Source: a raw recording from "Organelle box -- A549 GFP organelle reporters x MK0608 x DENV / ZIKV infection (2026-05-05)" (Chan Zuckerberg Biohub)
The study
Live human lung adenocarcinoma A549 cells carry one GFP organelle marker and one mCherry virus reporter. They are uninfected or infected with dengue (DENV) or Zika virus, with MK-0608, an inhibitor of viral genome replication, or its solvent DMSO, and imaged in 3D every 6 h on a spinning-disk confocal.

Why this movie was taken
It is one field of well C3, uninfected with 30 µM MK-0608, one of 16 fields; well C2 (uninfected, DMSO) is the vehicle control. Top left: GFP-TOMM20 (mitochondrial outer membrane). Top right: label-free phase, one plane. Bottom left: mCherry pAL40, a DENV infection sensor; sensors of this kind are generally ER-anchored and enter the nucleus once cut by the viral protease. Bottom right: merge, GFP green, mCherry magenta. Four frames, at 0, 6, 12 and 18 h after the first; drug timing is not given. 0.353 µm per pixel. GFP is a maximum projection that may not span the whole cell depth; fluorescence is shown at gamma 0.7 with fixed contrast and may saturate. Bleaching, drift and focus are uncorrected. Cells can move, divide or detach unseen between frames.

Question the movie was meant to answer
Without virus but with MK-0608, what do the mitochondria, the sensor signal and the cells look like over 18 h, and does anything change?

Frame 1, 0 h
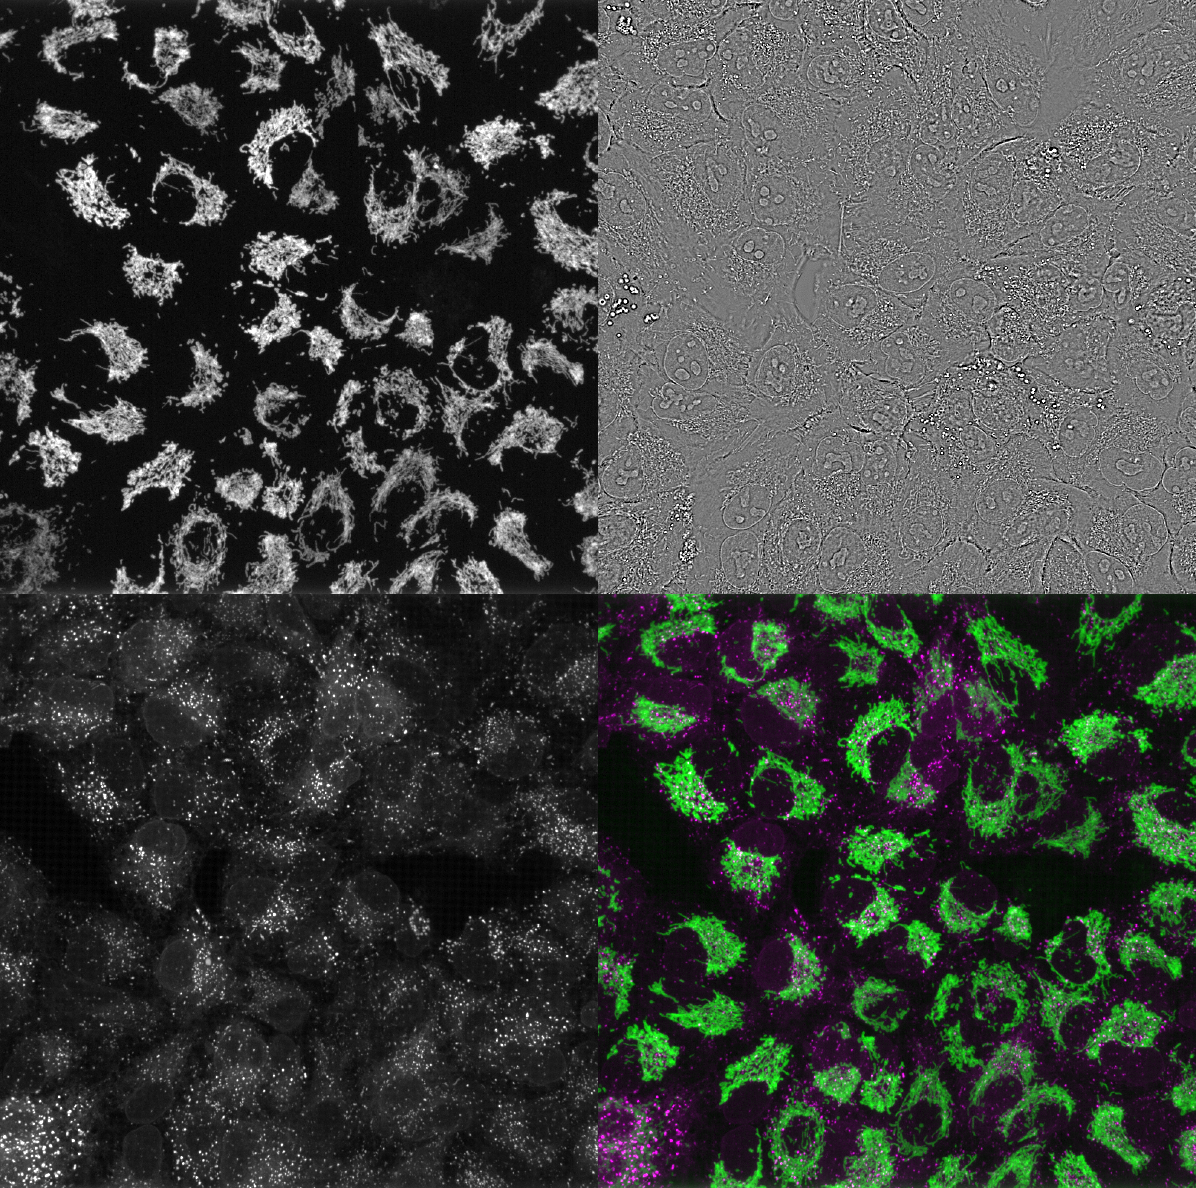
These are A549 lung cancer cells in an almost closed sheet, and the field tests whether MK-0608 alone disturbs them. MK-0608 is an adenosine analogue (7-deaza-2'-C-methyladenosine) that, once phosphorylated, stops the viral RNA polymerase. No virus is present here, so any effect would be on the host. Mitochondria are a sensible place to look, because the related 2'-C-methyl-ATP is used by human mitochondrial RNA polymerase in vitro and ends the growing RNA (PMC3499576).

The cells look healthy at this point. GFP-TOMM20 outlines dense networks of tubules with some short pieces, often massed on one side of the nucleus as a crescent and sometimes encircling it. This suggests fusion and fission are roughly balanced, with no general collapse into fragments. In phase, most cells are spread, with smooth nuclear outlines and distinct nucleoli, and refractile granules crowd the cytoplasm of some. Only one small gap, about 200 µm², is smooth and cell-free. The two larger areas dark in fluorescence hold granular cytoplasm and nuclei in phase, so they are cells expressing little of either marker.

The sensor, presumably uncleaved, gives a dim haze plus bright puncta clustered beside nuclei. These are probably lysosomes holding mCherry, which withstands acid and proteases there (PMC10085801), though aggregates or autofluorescence are possible. Some nuclei show faint diffuse signal and others are darker, so weak nuclear signal is part of the virus-free baseline. One cell at the field's edge has far brighter puncta and dimmer mitochondria, showing that expression or turnover varies between cells.

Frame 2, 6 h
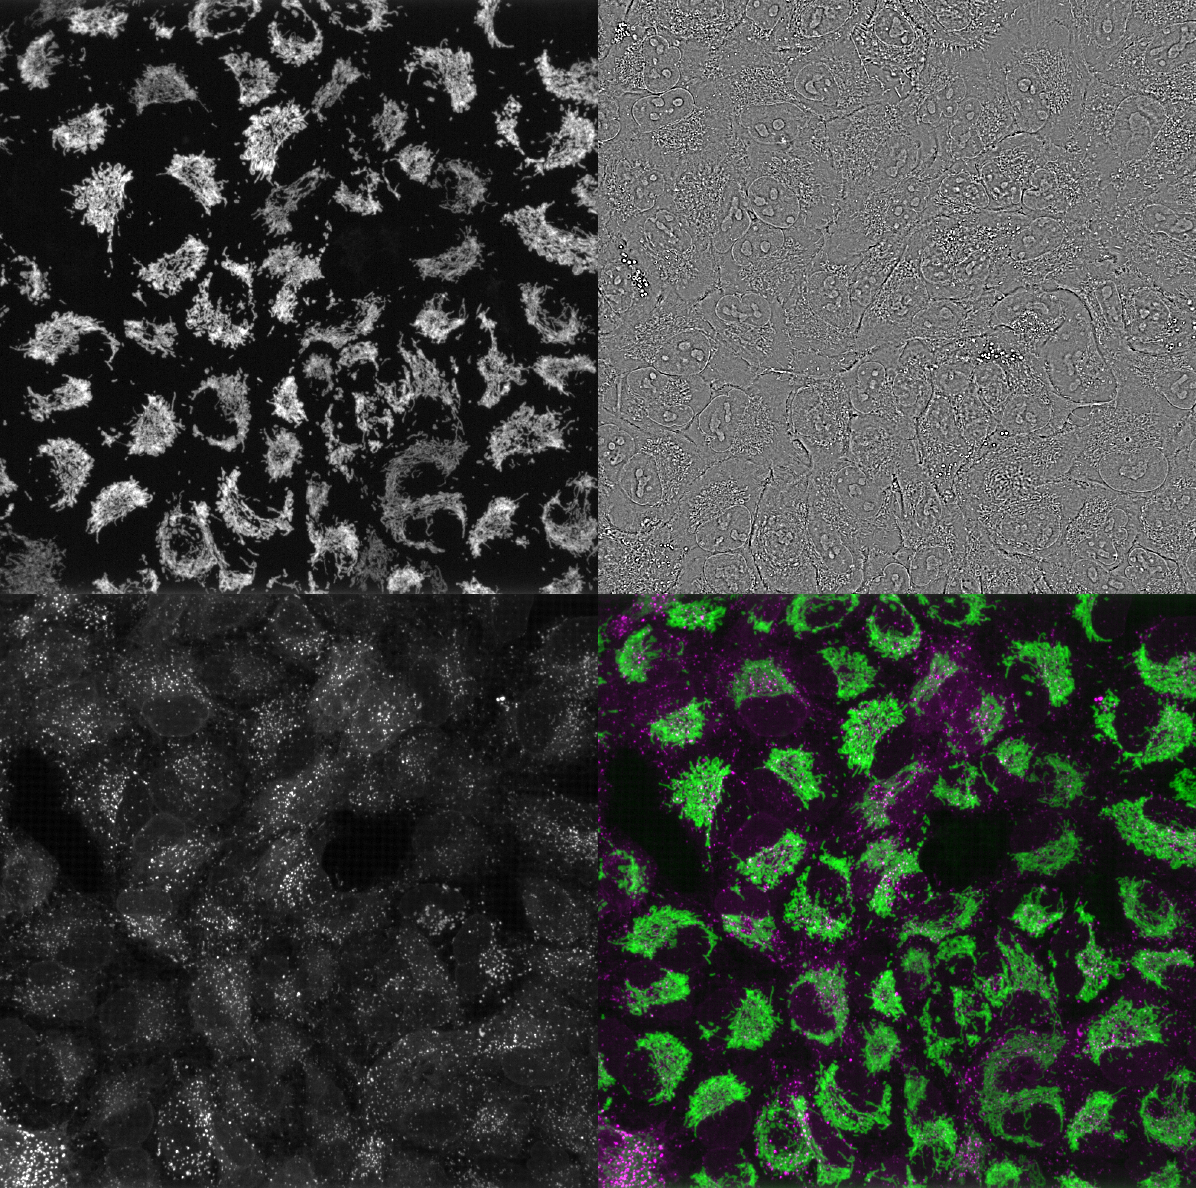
Over these 6 h the cells moved within the sheet and became slightly more numerous. Most mitochondrial networks have changed position, the one small cell-free gap is now covered by neighbouring cells, and I count about 70 nuclei in phase against just over 60 at 0 h. Division is the likely source of most of the extra nuclei, although migration into the field could add some and no mitotic figure is clear enough to catch one in the act.

GFP-TOMM20 still outlines tubules and short pieces, mostly massed on one side of each nucleus. A few cells have patchier networks while others carry long parallel filaments, so fusion and fission vary between cells without a shared shift to fragments or swelling. Detached short pieces make up the same small share of the labelled area as before. Blocked mitochondrial transcription might take longer to alter shape, so function remains untested.

Sensor puncta persist beside nuclei but are dimmer, by about a sixth for a typical punctum and more for the brightest, which bleaching or turnover could explain. Nuclei show no general gain, as expected without viral protease. The groups of refractile granules seen in several cells at 0 h are already about half as numerous.

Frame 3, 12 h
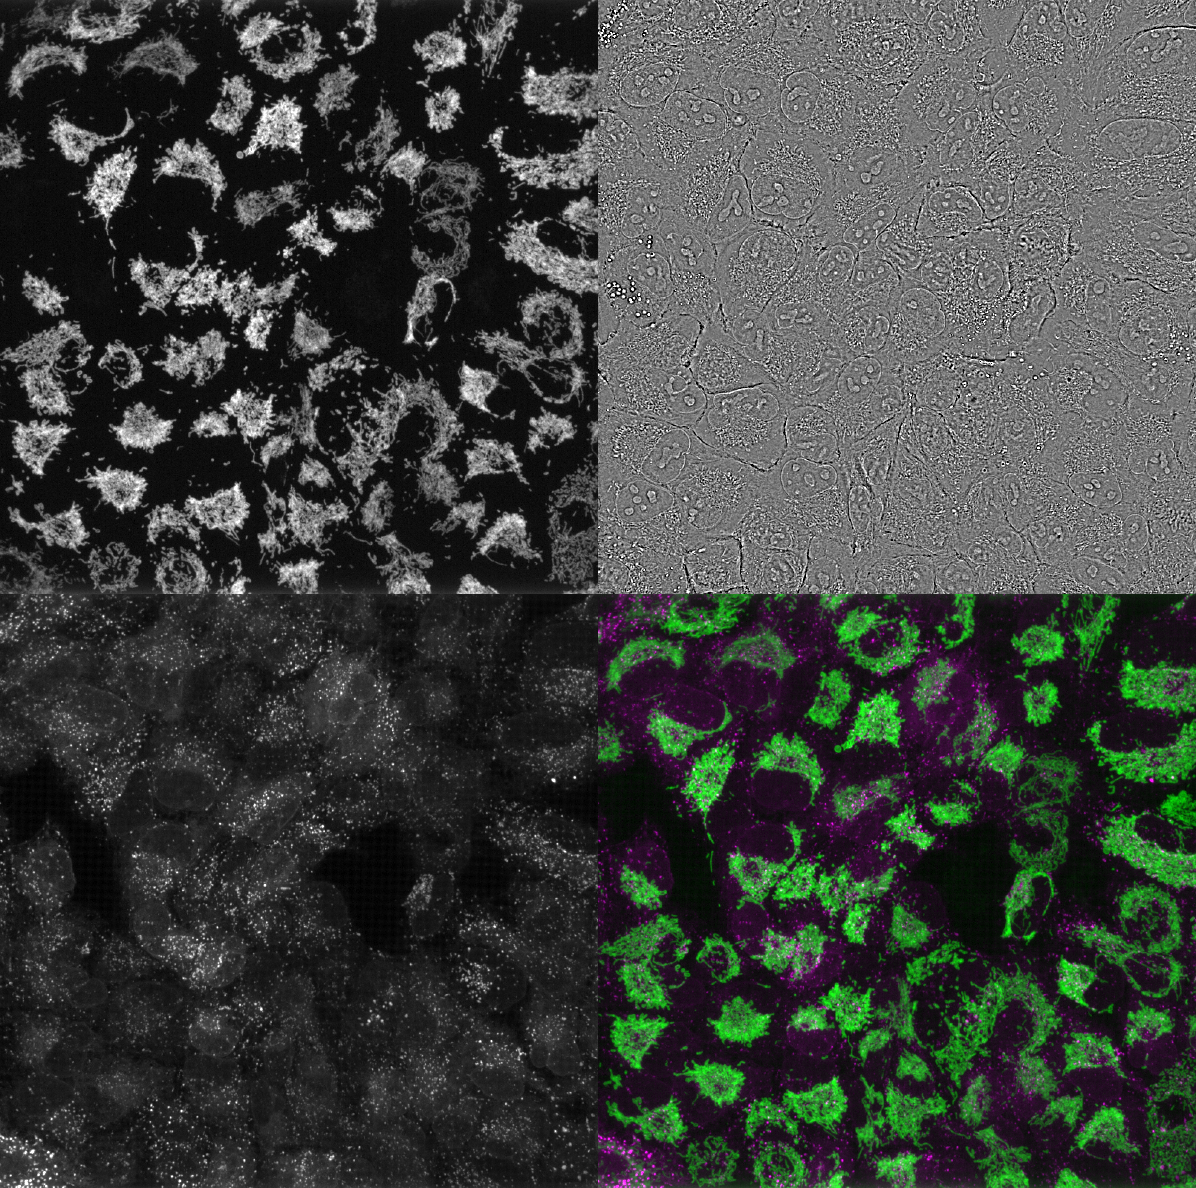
The sheet keeps rearranging and filling without a shared stress response. Nuclei now number nearly 80, and most mitochondrial networks have moved or changed outline with their cells; one row of them now lies almost end to end. Beside the central low-expressing cells, three cells are now stacked. Two have dim, open, fine networks, while the third draws its mitochondria into bright, tapering bundles and its sensor puncta into one tight mass, probably because the cell is stretched or squeezed between neighbours. Similar tapering arms of mitochondria occur in DMSO cells, so this shape alone is not a sign of drug damage. Phase shows no clear mitotic figure, so divisions between frames probably supply most of the added cells.

Across the field tubules still dominate. A few mitochondria form small rings, which can be curled tubules or, in other cells, a sign of stress, but they are too few to attribute to MK-0608, and one or two were already present at 0 h.

Sensor puncta are a little dimmer again, consistent with bleaching or turnover, and nuclei show no general gain. The fluorescence-poor central area is larger than at 6 h, yet phase shows nuclei and cytoplasm there, so low-expressing cells probably spread or moved rather than the sheet opening.

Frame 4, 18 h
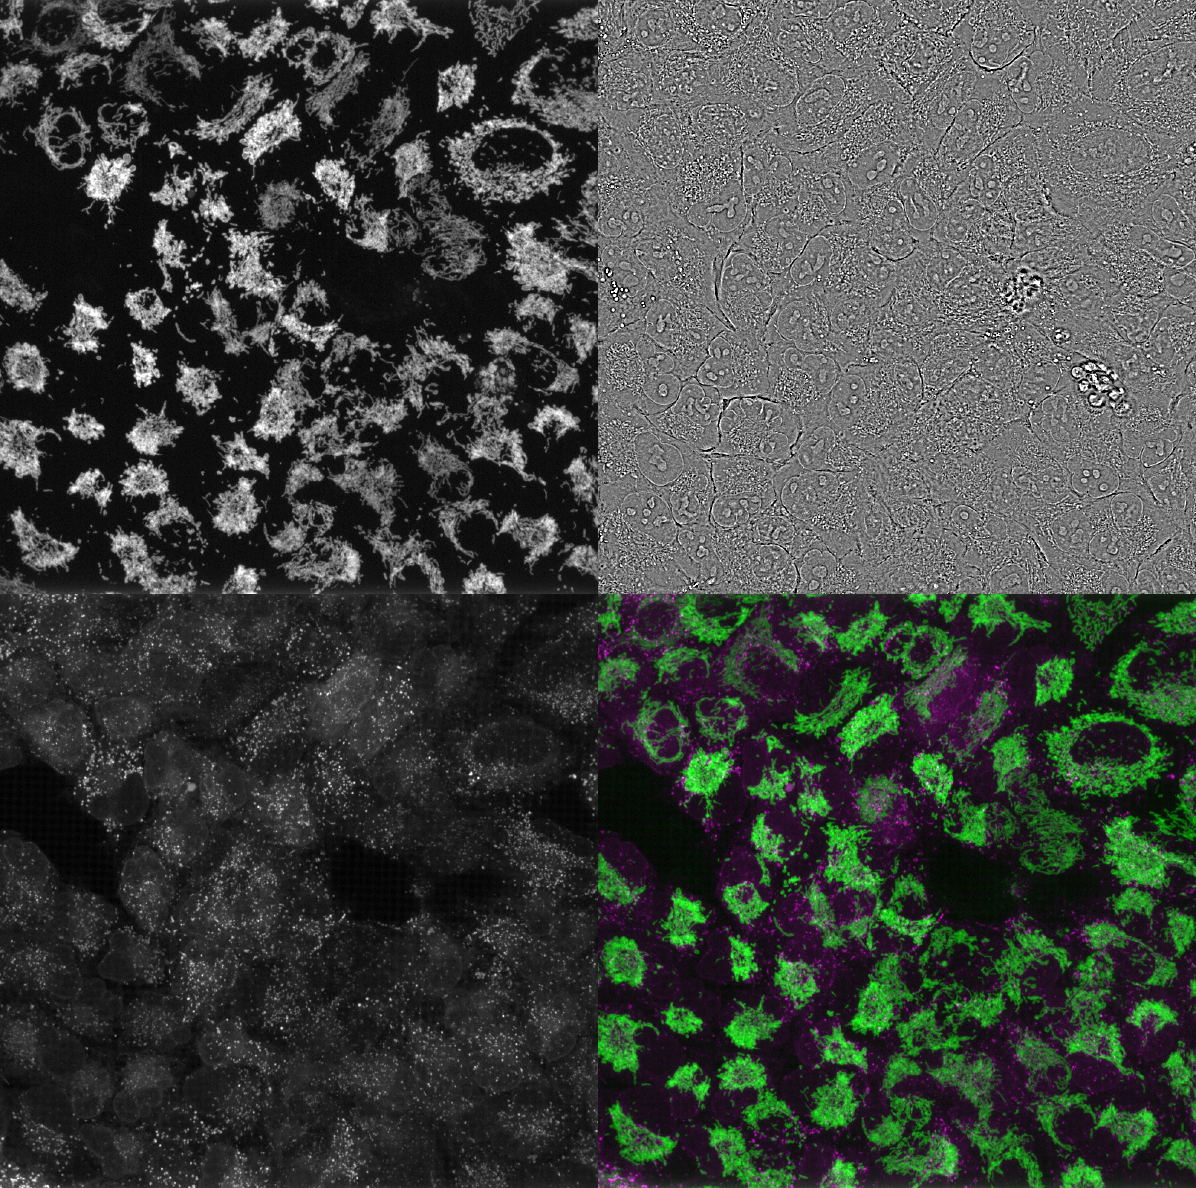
Two cells appear to have died, most likely by apoptosis, while the rest of the sheet stays intact and crowded, with just over 80 nuclei against just over 60 at 0 h. Phase now shows two tight clusters of refractile, bleb-like bodies that were absent at 12 h. One lies about where the cell with tapering mitochondrial bundles had been; that network and its mass of sensor puncta are gone and only faint specks remain, so this cell probably died, though it could have moved away. The other lies where a cell with a dense, compact network and coarse sensor puncta was at 12 h; GFP-TOMM20 there is now dim, blurred and patchy, so that cell is the likely second death. The bundles may have been early retraction, but DMSO cells carry similar ones, so the link is weak.

Neighbours remain spread, with nucleoli and mainly tubular mitochondria. Many networks are smaller than at 0 h, as expected when more cells share the area, and detached short pieces have not become commoner. One large cell, whose mitochondria formed a one-sided crescent at 12 h, now has them encircling its nucleus. Sensor puncta persist, and nuclear haze has risen only in step with the haze around it, so nothing suggests sensor cleavage.

Over 18 h there is no field-wide mitochondrial collapse or sensor activation, and the rise in cell number argues against a block to growth. Two deaths could be ordinary turnover, crowding, imaging stress or drug toxicity; only counts against DMSO wells can tell.

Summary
A549 cells build a dynamic sheet, and fusion, fission and transport shape the mitochondria within each cell. MK-0608 targets the viral polymerase, which is absent here, so only an effect on the host could appear. At 0 h the sheet was almost closed, with one small gap and some cells expressing little of either marker; GFP-TOMM20 outlined tubular networks, mostly massed beside nuclei, and the presumably uncleaved sensor gave dim haze and perinuclear puncta. By 6 h cells had moved and covered the gap. Nuclei rose from just over 60 to about 70, nearly 80 and just over 80 across the four frames, so cells probably divided between frames, although no mitosis was caught. At 12 h one cell had drawn its mitochondria into bright, tapering bundles. By 18 h two clusters of bleb-like bodies had appeared in phase, probably dead cells, one about where that cell had been and the other where a compact cell had been. The surrounding sheet stayed spread, with nucleoli and mainly tubular mitochondria in smaller networks, as expected from crowding. Sensor puncta became dimmer, without a nuclear gain beyond that of the surrounding haze.

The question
The movie answers largely for shape. All four frames show a living sheet whose mitochondria remain mostly tubular, with no field-wide fragmentation, swelling or loss; detached short pieces stay at about 2% of the labelled area. The sensor keeps its cytoplasmic puncta and weak, variable nuclear haze, so nothing resembles activation by viral protease. What changes is cell position, cell number, puncta brightness (a typical punctum loses nearly a third) and two probable deaths, seen only at 18 h. Three DMSO fields show the same dimming of puncta and the same stable share of short pieces, and their networks also become more numerous, so these changes need no drug effect. The DMSO fields began sparser, so growth rates and crowding cannot be compared closely. The two deaths cannot be assigned to MK-0608: two other drug-treated fields lack such clusters at 18 h, and one DMSO field already has one at 0 h. Unknown drug timing leaves slow effects open, and mitochondrial shape alone does not test transcription or respiration.

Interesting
1. Clusters of refractile granules stand out in several cells at 0 h and are about half as numerous by 6 h, after which a group near one edge persists to 18 h. They could be lipid droplets being consumed, or other vesicles being cleared. Two of three DMSO fields also lose such granules, so MK-0608 is not needed. Confidence is moderate for the loss, low for identity, because focus and migration could mimic it. A lipid-droplet dye with phase z-stacks in both wells would test it.

2. The cell whose mitochondria bundled at 12 h probably died by 18 h. Bundling could mark early retraction, but cells in DMSO fields carry similar tapering arms. Confidence is moderate for death, very low for the link. Imaging every 10 minutes with a caspase reporter would show the order.

3. One cell has an unusually large nucleus, about 28 µm long at 12 and 18 h, and its mitochondria go from a one-sided crescent to a full ring. It may be polyploid, which is plausible in an aneuploid cancer line, or just very flat. A DMSO cell with mitochondria ringing a large nucleus shows this does not require the drug. Confidence is high for the ring forming, low for ploidy. DNA-content staining and nuclear volumes, with and without drug, would decide.

